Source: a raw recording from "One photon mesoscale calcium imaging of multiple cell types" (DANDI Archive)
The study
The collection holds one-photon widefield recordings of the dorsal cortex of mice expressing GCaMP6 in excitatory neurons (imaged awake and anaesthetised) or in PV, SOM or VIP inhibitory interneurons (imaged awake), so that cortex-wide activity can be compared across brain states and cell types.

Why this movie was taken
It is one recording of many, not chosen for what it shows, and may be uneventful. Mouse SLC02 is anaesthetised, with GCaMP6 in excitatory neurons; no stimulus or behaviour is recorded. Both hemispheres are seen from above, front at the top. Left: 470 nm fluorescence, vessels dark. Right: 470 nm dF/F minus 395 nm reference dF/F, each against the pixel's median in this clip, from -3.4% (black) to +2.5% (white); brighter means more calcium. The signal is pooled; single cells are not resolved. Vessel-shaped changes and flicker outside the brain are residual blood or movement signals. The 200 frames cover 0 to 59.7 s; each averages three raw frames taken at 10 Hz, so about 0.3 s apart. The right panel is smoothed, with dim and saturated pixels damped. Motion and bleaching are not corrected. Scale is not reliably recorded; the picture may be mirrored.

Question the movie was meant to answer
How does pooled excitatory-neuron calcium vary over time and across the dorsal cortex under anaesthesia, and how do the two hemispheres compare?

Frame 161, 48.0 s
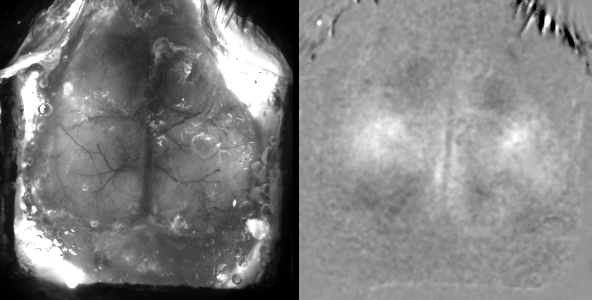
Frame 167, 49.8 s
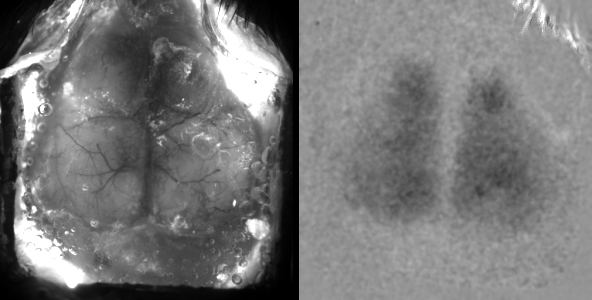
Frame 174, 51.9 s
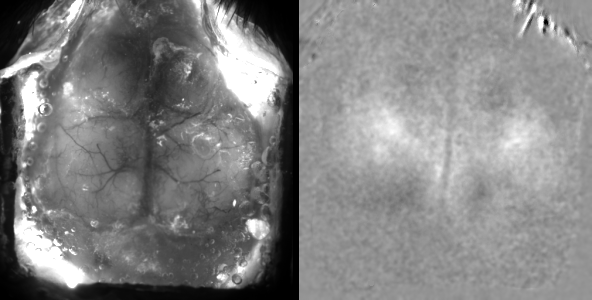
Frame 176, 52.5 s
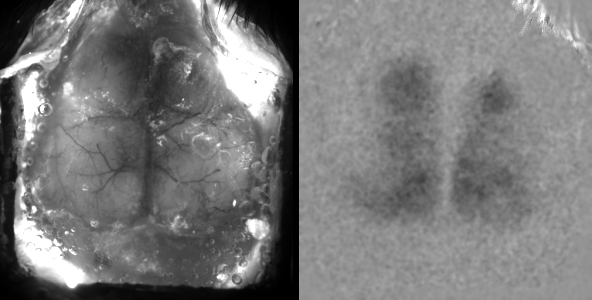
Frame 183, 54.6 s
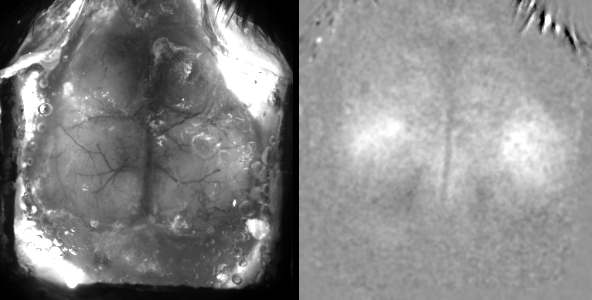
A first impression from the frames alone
Late up states repeatedly ignite far laterally, then peak nearer the midline on both sides at once. Frames show far-lateral peaks at 47.7 s giving way to more medial peaks at 48.0 s, and again at 54.3 to 54.6 s; the notes record the same at 51.6 to 51.9 s and a version at 57.9 to 58.8 s. At 47.7 s the medial tissue is still low, so it is recruited late. The order is mirrored, so each cortex is either invaded from its lateral edge or driven by a symmetric sequence. Inference: local recurrent spread, or thalamic drive to lateral and then medial sites. Established: slow waves under anaesthesia can travel, but a fixed mirrored inward route that appears only in the last quarter of the clip is worth explaining. Only two time points resolve each shift.

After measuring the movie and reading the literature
Outer touch cortex brightens before an inner patch
In about half of the active episodes late in this one-minute recording of an anaesthetised mouse, an outer strip of probable touch cortex brightened a fraction of a second before a patch closer to the midline, in mirror image on both sides of the brain.

What could not be tested comes first. Only 0.3 s averages of the raw 10 Hz frames are available, so onset maps, the decisive test, could not be made; nor could other clips of this mouse, anaesthetic depth or the thalamus be examined.

Under anaesthesia the cortex alternates between quiet and active periods, and activity can reach areas in a set order. The first reader noticed that late in this clip activity began far to the side in both hemispheres and then peaked nearer the midline.

That order is real in this bout. Of six late events found automatically, three were led by lateral cortex by more than 0.1 s on both sides and none by medial cortex; a fourth, at frames 163-165, was missed by the detector but is plain in the traces. The rest were near-ties, and the count alone is too small for significance (p=0.125). In the clearest events lateral cortex brightened while tissue about 30 px nearer the midline was still dimming. The continuous lag measure is lateral-first in both hemispheres (0.49 and 0.52), absent in earlier parts of the clip, with p=0.013 after allowing for choice of window. None of 17 earlier events met the same mark. Image movement is at most 0.04 px, uncorrected 470 nm light shows the same order, and rises lag as much as falls. Averaging could distort short lags through aliasing, but is an unlikely source of the 0.3-0.5 s leads.

The interpretation needs changing. A sweep from the edge to the midline should get steadily later; instead the lag climbs to about 0.16 s at a patch partway in and then shrinks. The simplest reading is that a discrete medial patch, probably medial somatosensory cortex, is recruited late. A fast wave into that patch remains possible. Cause, area names and any link to anaesthetic depth are untested.

Replication is weak. In SLC11 the continuous measure is lateral-first (p=0.009), with paired patches in its lead-lag map; the awake recording of SLC02 is weaker (p=0.028) and SLC12 is not significant. By event count none of the three is significant. The claim therefore stays with one bout in one mouse.

The record reports no such analysis, and the source paper was not found. The nearest paper opened, PMC8055070, already describes hemisphere-symmetric waves with a medial-lateral component and preferred somatosensory sources and sinks; PMC5401891 describes somatosensory-origin motifs that change with depth. What is left is the particular lateral-then-medial order in a late bout: a new example of a known kind.

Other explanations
1. Continuous wave from the lateral edge into the medial patch (about 25%). For: the bright edge moves inward between 182 and 183 and between 189 and 190; lag is graded between sites. Against: left maxima cluster at x 65-75 and 94-99, and lag falls again medial to x=104, so it does not sweep to the midline. At 0.3 s a fast wave and two sites firing in turn look alike.
2. Thalamic drive to lateral then medial sites (about 10% as sole cause); untested. Mirror symmetry fits this and callosal coupling.
3. Slower calcium kinetics or residual blood signal medially (about 5%). Against: lag in rises, medial falling as lateral rises, 470 nm alone.
4. Selection or averaging (about 5%). The bout was picked by a reader; maximum-window p=0.013. Three-frame averaging could blur or alias rhythms above 1.67 Hz and distort short lags. Power in 1.1-1.67 Hz is only 4-9%, which does not exclude folding. It could hardly make the 0.3-0.5 s leads at 174 and 183 unless fast rhythms were folded.
5. Image movement: excluded at the measured shift.

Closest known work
Nearest: PMC8055070 (opened, passages read), bihemispheric voltage imaging in anaesthetised mice. Same: hemisphere-symmetric waves whose main mode is anterior-posterior 'with a smaller medial-lateral component'; sources and sinks at preferred sites, sources mostly in S1; one mode is a sink (or source) in somatosensory cortex. Differs: delta-band voltage; the passages read name no lateral-S1-then-medial-S1 order confined to a bout. Left as new: only that order and its bout-like appearance.
PMC5401891 (opened, passages): slow-wave motifs under barbiturate; somatosensory origins, and incidence changing with depth. Its named S motifs run S to V and S to RS.
PMC5174115 (opened, passages): review of mirrored bilateral slow-wave motifs, citing Mohajerani 2010 and 2013, which could not be opened.
PMC7026117 (opened, passages): bilateral spontaneous limb and whisker motifs under isoflurane; no ordering in the passages read.
PMC7189682 (opened, passages): calcium slow-wave origin maps; a method that could measure this.
PMC7835516 (abstract only): focal-onset bursts in rats with shifting foci, typically spreading in <100 ms.

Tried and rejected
Measurements that went against the reading: late-event sign test p=0.125, or 0.25 with call-9 medial ROIs (3 v 0 of 6); whole clip 10 v 5 of 23 (p=0.30), and 6 v 6 of 24 with the call-9 ROIs; frames 1-158 6 v 5 of 17, or 3 v 6 of 18 with the call-9 ROIs; other mice not significant by event. First-frame rise fraction: late 4 v 0 with 3 ties, p=0.08; null elsewhere. The strict threshold test found only 164, and in SLC11 found 1 lateral-first and 2 medial-first, in SLC12 1 and 1. Lag maps in SLC12 and awake SLC02 do not show clean paired patches; SLC11's was masked and its maximum lies at the mask edge, although its lead-lag map does show paired patches.
Rejected rivals: image motion; 395 nm subtraction as sole source; slow decay alone; a steady lateral-to-midline sweep.

